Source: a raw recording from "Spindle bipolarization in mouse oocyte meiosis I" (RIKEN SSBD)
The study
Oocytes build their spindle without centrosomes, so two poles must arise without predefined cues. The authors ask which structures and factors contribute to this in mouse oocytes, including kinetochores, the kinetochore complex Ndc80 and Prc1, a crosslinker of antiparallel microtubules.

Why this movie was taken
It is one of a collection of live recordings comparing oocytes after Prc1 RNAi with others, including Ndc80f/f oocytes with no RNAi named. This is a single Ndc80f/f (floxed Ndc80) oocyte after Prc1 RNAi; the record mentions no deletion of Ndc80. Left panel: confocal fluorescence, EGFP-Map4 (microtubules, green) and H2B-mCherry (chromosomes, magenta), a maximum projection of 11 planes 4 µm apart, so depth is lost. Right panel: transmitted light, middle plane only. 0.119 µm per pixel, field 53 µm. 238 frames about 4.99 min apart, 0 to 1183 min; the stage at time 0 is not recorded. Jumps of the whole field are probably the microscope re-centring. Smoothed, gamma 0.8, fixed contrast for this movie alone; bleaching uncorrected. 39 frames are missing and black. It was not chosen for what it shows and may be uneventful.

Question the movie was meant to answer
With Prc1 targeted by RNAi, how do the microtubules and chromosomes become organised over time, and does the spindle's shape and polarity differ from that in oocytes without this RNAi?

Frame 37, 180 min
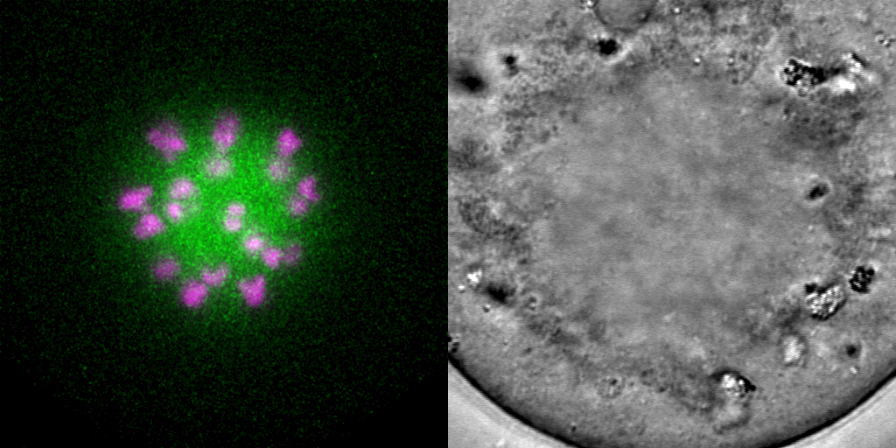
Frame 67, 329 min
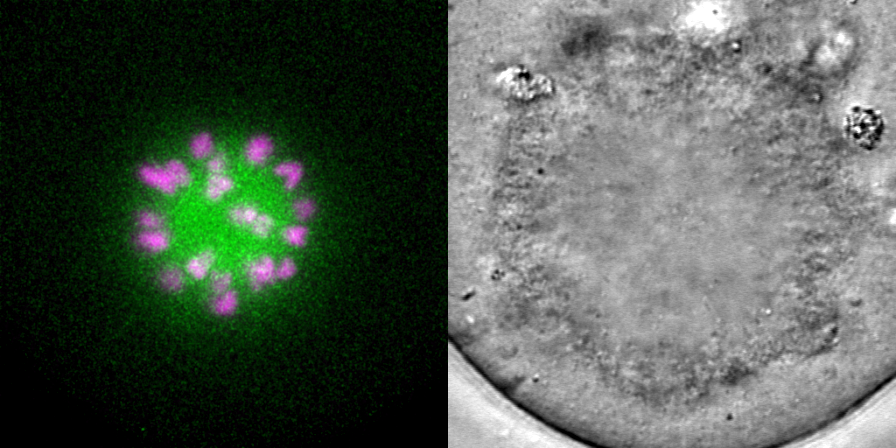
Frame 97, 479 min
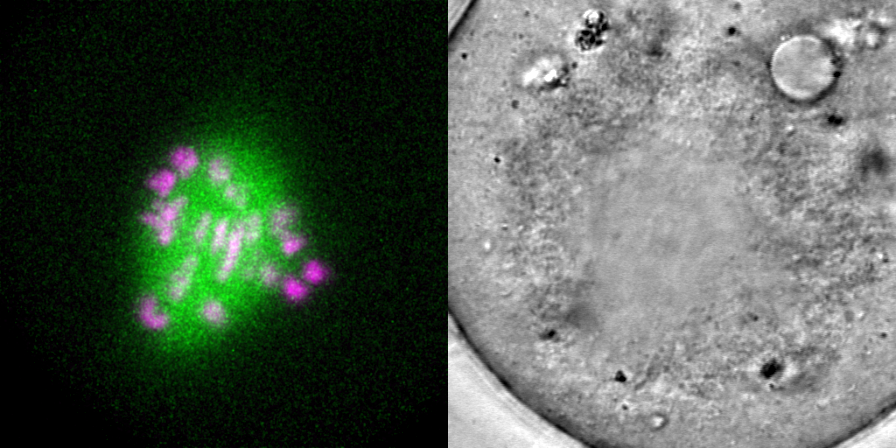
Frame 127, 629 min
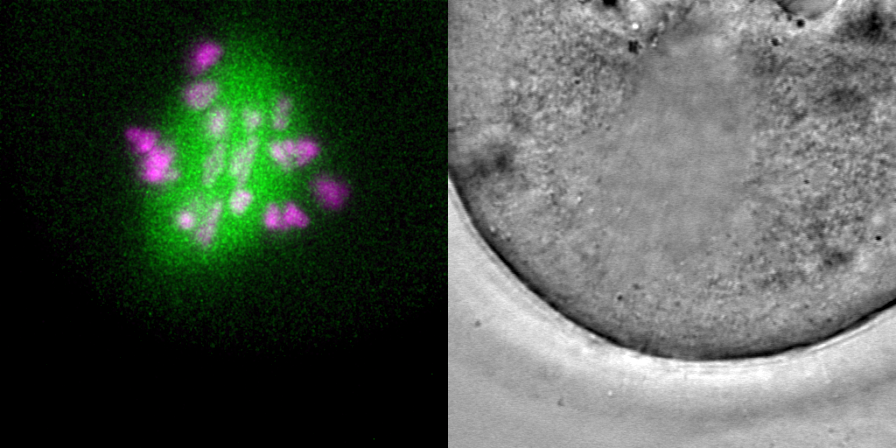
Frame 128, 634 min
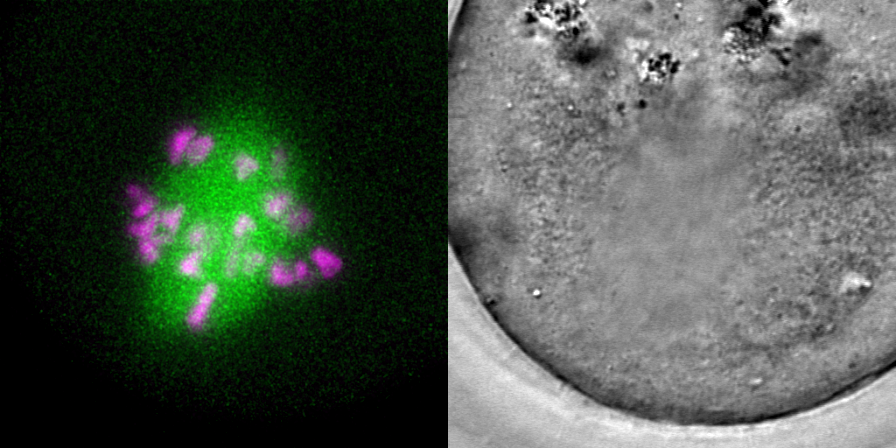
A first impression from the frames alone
The bipolar axis appears in the same image plane as the preceding face-on chromosome ring. Between 334 and 404 min the bivalents leave the middle of the ball and form a ring. The projection covers 11 planes, so the empty middle probably means few chromosomes lie above or below it, as in a belt seen face-on. The axis of such a belt should point along the view. By 439 min, however, stretched bivalents and Map4 extend within the image plane, while an arc of compact bivalents still follows the old rim. Either the spindle turned through nearly a right angle in roughly 35-75 min, or it elongated within the plane of the ring rather than perpendicular to it. The second would uncouple belt geometry from axis choice. It could also explain why some rim bivalents end up at the flanks and others near an end.

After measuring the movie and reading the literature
Chromosome ring was probably tilted, not face-on
In one mouse egg cell, a short-lived ring of chromosomes seemed to face the viewer just before the spindle stretched sideways, but a weak sideways axis was already measurable before the ring cleared, so a tilted ring is a simpler, though unproven, reading than a right-angle turn.

The deciding test, comparing ring normal with spindle axis in the z-stacks, cannot be run on this projected movie. What follows is one Prc1 RNAi oocyte and one control.

A mouse oocyte starts meiosis with a ball of microtubules carrying 20 bivalents on its surface. They normally gather into a belt around the future equator, and the spindle lengthens at right angles to it. The first reader took a ring with an empty middle as a face-on belt and was puzzled that the spindle then lengthened in the image plane.

Seen. The ring is real but brief: in all 4 visible frames of 384-404 min no bivalent centre is nearer than 4.7 um; the middle is occupied before and refills within 5-10 min. In-plane elongation is real: Map4 aspect ratio 1.23-1.43 at 429-449 min.

Why face-on is not established. A weak Map4 axis at 53-58 degrees is present at 354-369 min, before the ring clears. In 9 of 10 visible frames of 354-409 min the chromosomes are spread almost perpendicular to it, a relation found in 1 of 42 earlier frames and 1 of 21 control frames. These frames form one episode. Simulated belts reproduce the hollow, elliptical, perpendicular pattern 3-5 times more often when thin and tilted 30-43 degrees than when face-on. A belt at 43 degrees would also spread 4.8 um along the projected axis, matching 4.83 um measured at 404 min. Neither a right-angle turn nor growth within the belt is then needed (inference).

What goes against this. Map4 is nearly round in the hollow frames, and its axis later swings from 21 degrees at 429 min to 69 at 479 min. In the control, the weak Map4 axis ran along the belt in 3 of 7 frames. A random face-on ring is this elliptical 23% of the time. A thick belt turning through 90 degrees would leave a spread of 3.9-4.5 um, close to the 4.1-4.3 um at 459-469 min, and some late frames match a foreshortened ring better. Growth within a face-on belt is likewise not excluded. Map4 and H2B report shape only; cause and any role of Prc1 are untested.

Literature. The source reports delayed bipolarization and misalignment after Prc1 RNAi, with no belt orientation in the passages read. PMC12457643 summarises the belt, the lengthening after it, and earlier stretching of inner than outer bivalents, an ordinary reason why rim bivalents stay compact. I judge this most likely to be ordinary belt-to-spindle reorganisation seen obliquely, made puzzling by the maximum projection.

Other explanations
(a) No true belt, a shell whose near and far caps cleared transiently: about 20%. For: median radius 8.0-8.3 um matches a uniform shell (8.2), chance clearing of 4.5-5 um has P 0.04-0.10, centre refilled in 5-10 min. Against: joint pattern P 0.001.
(b) Turn of nearly 90 deg of a face-on belt: about 12%. Thin belts are disfavoured: a turn would leave a spread of 0.6-1.7 um along the axis, but the minimum measured was 3.98 um (frame 103; fixed 50 deg reference although the axis had moved). A thick belt (half-height 7-8 um) would leave 3.9-4.5 um, close to frames 93-95 (4.1-4.3), so it is NOT excluded. In the control the measure fell from 5.5 to 2.4 um at frame 53. Foreshortening frame 82 lowers its match to frames 87 and 90 but raises it for 92 (0.30 to 0.41) and 95 (0.33 to 0.47), which goes against my reading.
(c) Elongation within a truly face-on belt (uncoupling): about 13%. It predicts the unchanged spread as well as the tilted belt does; only the 3-5 fold pattern advantage speaks against it.
(d) Artefact or other: about 5%. Measures are relative to Map4 or H2B centroids; H2B bleed-through would pull the Map4 axis the other way, and interpolating chromosomes out at 354-369 min gives 47-59 deg. The maximum projection itself does create the puzzle, because tilt and depth are lost.

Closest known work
Nearest opened: PMC12457643 (passages). Same: chromosomes move along the spherical spindle's surface to the rim of the future equator (prometaphase belt, credited to Kitajima 2011), elongation stretches bivalents, inner ones earlier than outer ones (credited to Takenouchi 2024); with half the Kif11, inner pairs stretch and outer ones do not; the spindle axis is defined as the third principal component of chromosome positions. Differs: Kif11 rather than Prc1; turning of the belt is not measured in the passages read. Left as new: nothing established; whether belt and axis can uncouple after Prc1 RNAi is open.
PMC7253481 (source, opened): same kind of oocyte, no axis orientation. PMC12214816 (passages opened): MPS1 inhibition delays bipolarization, no ring-versus-axis test in passages read. Kitajima 2011 and Takenouchi 2024 not opened.

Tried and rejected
My first reading, a thick belt tilted about 43 deg, was dropped: for half-heights of 5-7 um at 43 deg the centre would be hollow in only 8-22% of simulations. I also dropped the claim that a right-angle turn is excluded by the absence of collapse, as that holds only for thin belts. Segmentation finds 14-22 objects instead of 20, so hidden bivalents cannot be counted. Bivalent elongation in hollow frames (0-2 per frame) gives no axis. In-plane registration shows no abrupt in-plane turn in frames 74-93 (-4 to +8 deg) but cannot test out-of-plane turning.

